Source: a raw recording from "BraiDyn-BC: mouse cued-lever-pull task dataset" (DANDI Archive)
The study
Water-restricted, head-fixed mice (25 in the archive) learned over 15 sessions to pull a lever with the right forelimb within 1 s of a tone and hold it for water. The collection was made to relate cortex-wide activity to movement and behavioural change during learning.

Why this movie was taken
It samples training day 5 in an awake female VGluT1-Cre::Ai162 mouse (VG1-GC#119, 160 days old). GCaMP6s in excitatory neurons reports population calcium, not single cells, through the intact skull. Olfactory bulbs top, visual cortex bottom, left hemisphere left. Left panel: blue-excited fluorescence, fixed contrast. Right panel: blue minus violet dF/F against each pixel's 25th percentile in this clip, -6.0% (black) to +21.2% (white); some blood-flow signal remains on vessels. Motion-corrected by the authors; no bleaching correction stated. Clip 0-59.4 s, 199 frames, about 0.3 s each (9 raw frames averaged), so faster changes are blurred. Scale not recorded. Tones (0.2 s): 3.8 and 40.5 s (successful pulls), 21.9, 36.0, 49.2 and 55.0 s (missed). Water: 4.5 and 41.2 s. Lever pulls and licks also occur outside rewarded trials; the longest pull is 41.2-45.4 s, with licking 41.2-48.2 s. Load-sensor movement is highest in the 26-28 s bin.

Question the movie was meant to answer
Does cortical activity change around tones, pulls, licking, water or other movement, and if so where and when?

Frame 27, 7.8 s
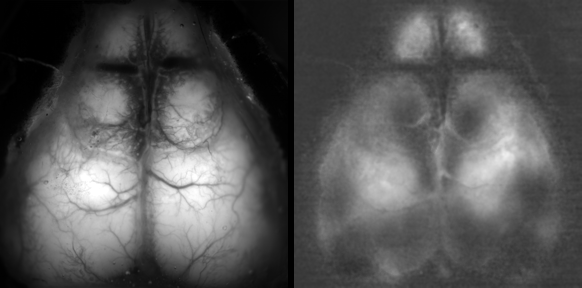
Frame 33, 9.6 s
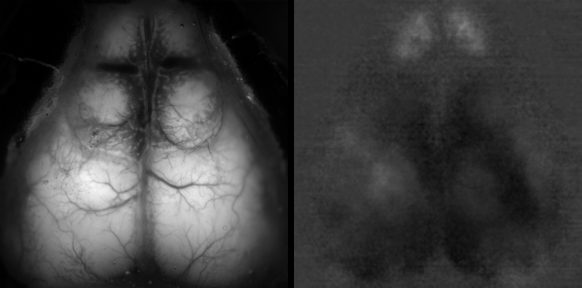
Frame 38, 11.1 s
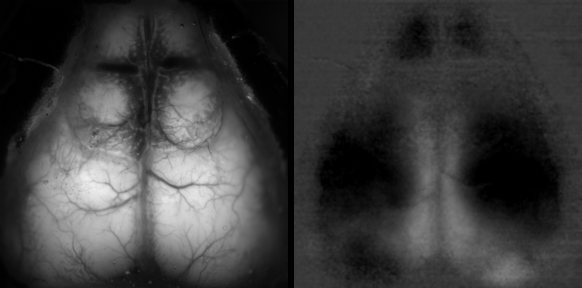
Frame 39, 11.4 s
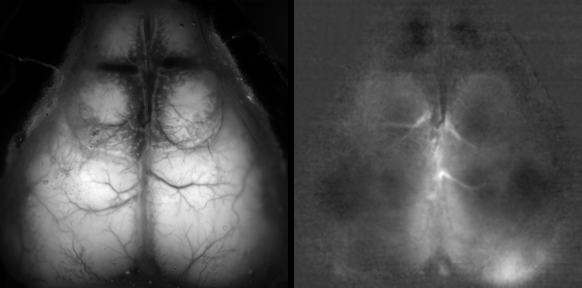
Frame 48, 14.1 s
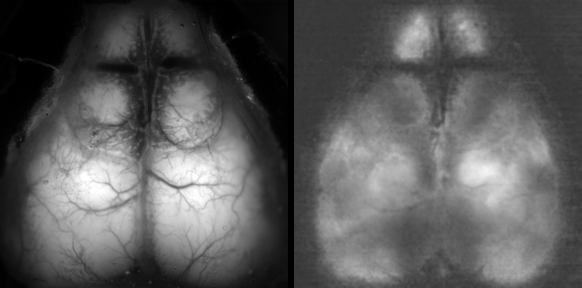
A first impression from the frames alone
Bulb calcium at the tone separates the two hits from the four misses. Seen: the bulbs are clearly bright in the frames at or just after all four missed tones (21.9, 36.0, 49.2, 55.2 s). Around the first hit they are only faintly raised (3.3 s) or near baseline (4.8 s), and at the second hit they are far below baseline (40.5-40.8 s). The exact frame of the 3.8 s tone is not on the sheets. Inference: low bulb drive, perhaps slow or paused sniffing, may mark a state in which the mouse can respond, while high bulb drive may mark active sampling or the tail of a movement bout. The main alternative is that misses simply follow recent movement, since bulbs surge after bursts; but at 21.9 s the bulbs are bright with no sensorimotor burst then under way. Six tones cannot establish this and the pattern was chosen after looking.

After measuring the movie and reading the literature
Bulb brightness does not reliably separate hits from misses
In this one-minute clip the mouse's olfactory bulbs were dimmer at the two tones it answered than at the four it missed, but just before the tone one hit and one miss were equal within error, earlier body movement and movement areas of cortex split the same tones as well, and the split failed in another session of the same mouse.

Breathing was not measured, whole sessions were not available, and the two tests that could be run, repetition and movement control, came out against the claim.

The olfactory bulbs of this mouse brighten and darken every few seconds with no odour presented. Left and right move together (r=0.98), and corrected and uncorrected signals agree. The swings tend to follow cortex-wide activity by about a second and rise with body movement. Sniffing is the likely driver: awake mouse bulbs change with sniff bursts without odour (PMC3610170), and the source paper says bulb traces match pupil dilation around lever pulls. That link is inferred here.

In the frame containing the tone, the bulbs are dimmer at both hits than at all four misses. A predictive state must show before the tone. There the 3.8 s hit (2.8%) and the 21.9 s miss (3.1%) are equal within error, and over 0.6 s the hit is brighter. The miss looked bright because a brief transient was caught mid-rise and frame averaging mixes time before and after the tone. The contrast rests on three bright misses and one dark hit. Somatosensory and lateral cortex split these six tones equally well, and so does body movement in the last full 2 s bin before the tone.

Full separation repeats in 0 of 2 testable movies. In the same mouse on day 1, two of five misses came with bulbs near their lowest. In another mouse the direction agrees, with only two misses.

Some evidence goes the other way. Pooled over three movies from two mice, 31 of 38 hit-miss pairs have the lower bulb before the answered tone (AUC 0.82; circular-shift p=0.032 one-sided, 0.053 two-sided), peaking just before the tone; pooled cortical regions do not show this. Without the clip that prompted the idea, p=0.105. After removing body movement the pooled AUC is 0.61 (p=0.28), and 0.50 in the other two movies, though in this clip the split survives.

The first reader's alternative is half right. Recent pulling is largely equalised by the task, which restarts its 3-4 s wait after a pull, but general body movement before the tone is not.

The best reading is a slow movement-linked signal sampled by few tones. A weak state effect would resemble known work, in which widefield fluorescence is slightly lower before answered trials (PMC7758730). A fair test would use all sessions, pre-tone frames only, with movement, licking, pupil and nose video as covariates.

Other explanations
1. A weak bulb-linked state effect beyond movement: a mouse with slower sniffing is readier to answer. About 10%. For: the pooled tendency above, its peak just before the tone, and all four hits in the hits-only movies at the 8th-35th percentile of bulb signal. Against: two of five day-1 misses at minimal bulb signal; AUC 0.50 in the other two movies once load is removed; 0.68, p=0.13 pooled after removing lagged cortex.

2. Misses follow recent movement (the first reader's alternative). Partly supported, and part of my best explanation. For general body movement: load before the tone splits this clip 8 of 8 and pools at AUC 0.75. For lever pulls as such it is not supported: the task restarts its 3-4 s wait after a pull (PMC12307678), five of six tones come 3.4-3.8 s after the last pull (the exception is the 40.5 s hit, 8.1 s), and time since pull or lick does not separate outcomes (AUC 0.64 and 0.56, p=0.21 and 0.40). Licking ended only 1.0 and 2.3 s before the misses at 49.2 and 55.0 s.

3. A sniff evoked by the tone. About 5% here. The 21.9 s transient began before the tone. Day-1 misses at 39.7 and 51.2 s rise after it (+4.9, +2.5%), but others fall or stay flat and the SD of such changes is 5.1%.

4. Haemodynamics, motion or processing. About 5%. Corrected and uncorrected traces agree, the bulbs agree and background is flat; the pooled result is similar in raw blue (AUC 0.79). The violet channel alone was not available. Averaging nine raw frames puts pre- and post-tone time in the tone frame, and that, with still sheets that skip frames, made the 21.9 s miss look clearly bright. Excerpting 60 s gives the tiny sample and the clip-specific baseline.

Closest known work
PMC7758730 (opened), the nearest: widefield calcium imaging in mice during decision tasks. Pre-stimulus cortical state differs between Choice and Miss trials; 3-6 Hz power is higher before misses, and mean baseline fluorescence shows a small but significant decrease before Choice trials. Same: low fluorescence before answered trials. Differs: dorsal cortex, no bulb in the passages read, many mice and sessions, enforced quiescence. What would be left as new is only that the bulb carries such a difference beyond movement, which the data here do not establish.

PMC3610170 (opened): awake mouse olfactory bulb calcium. Bursts of fast sniffing change overall bulb activity without odour, and bulb fluctuations can be used to infer sniffing. Same: large shared bulb swings with no odour. Differs: no task or hit/miss comparison.

PMC12307678 (opened): the source paper; bulb traces resemble pupil dilation around pulls. Differs: no outcome comparison before the cue in the passages read.

PMC6893036 (abstract only): locomotion raises oxygenation in frontal cortex and olfactory bulb, modulated by respiration. A haemodynamic lead, not a test.

Searches for pre-cue sniffing or bulb activity predicting response omission in a non-odour task returned no direct match.

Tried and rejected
Duplicate frames, clipping, background drift and corrected-versus-uncorrected checks: no artefact found. Time since last pull and last lick: no significant separation. Mean bulb signal over the preceding 6 s: AUC 0.375 in this clip, 0.63 pooled. Just after the tone, 0-0.6 s: pooled AUC 0.66, p=0.18. Tone-evoked bulb change: no consistent response. Left bulb only in rec_16131058, where the right bulb is barely visible and the two correlate at only r=0.55: pooled AUC 0.79, one-sided p=0.046. Cortical regions were placed on this mouse's layout and not registered for rec_16131058, so the pooled regional result is approximate. Positive check: the measure captures the bulb surges after movement bouts and the dark bulbs at 40.5 s. A check failed on a syntax error and was rerun as a check.

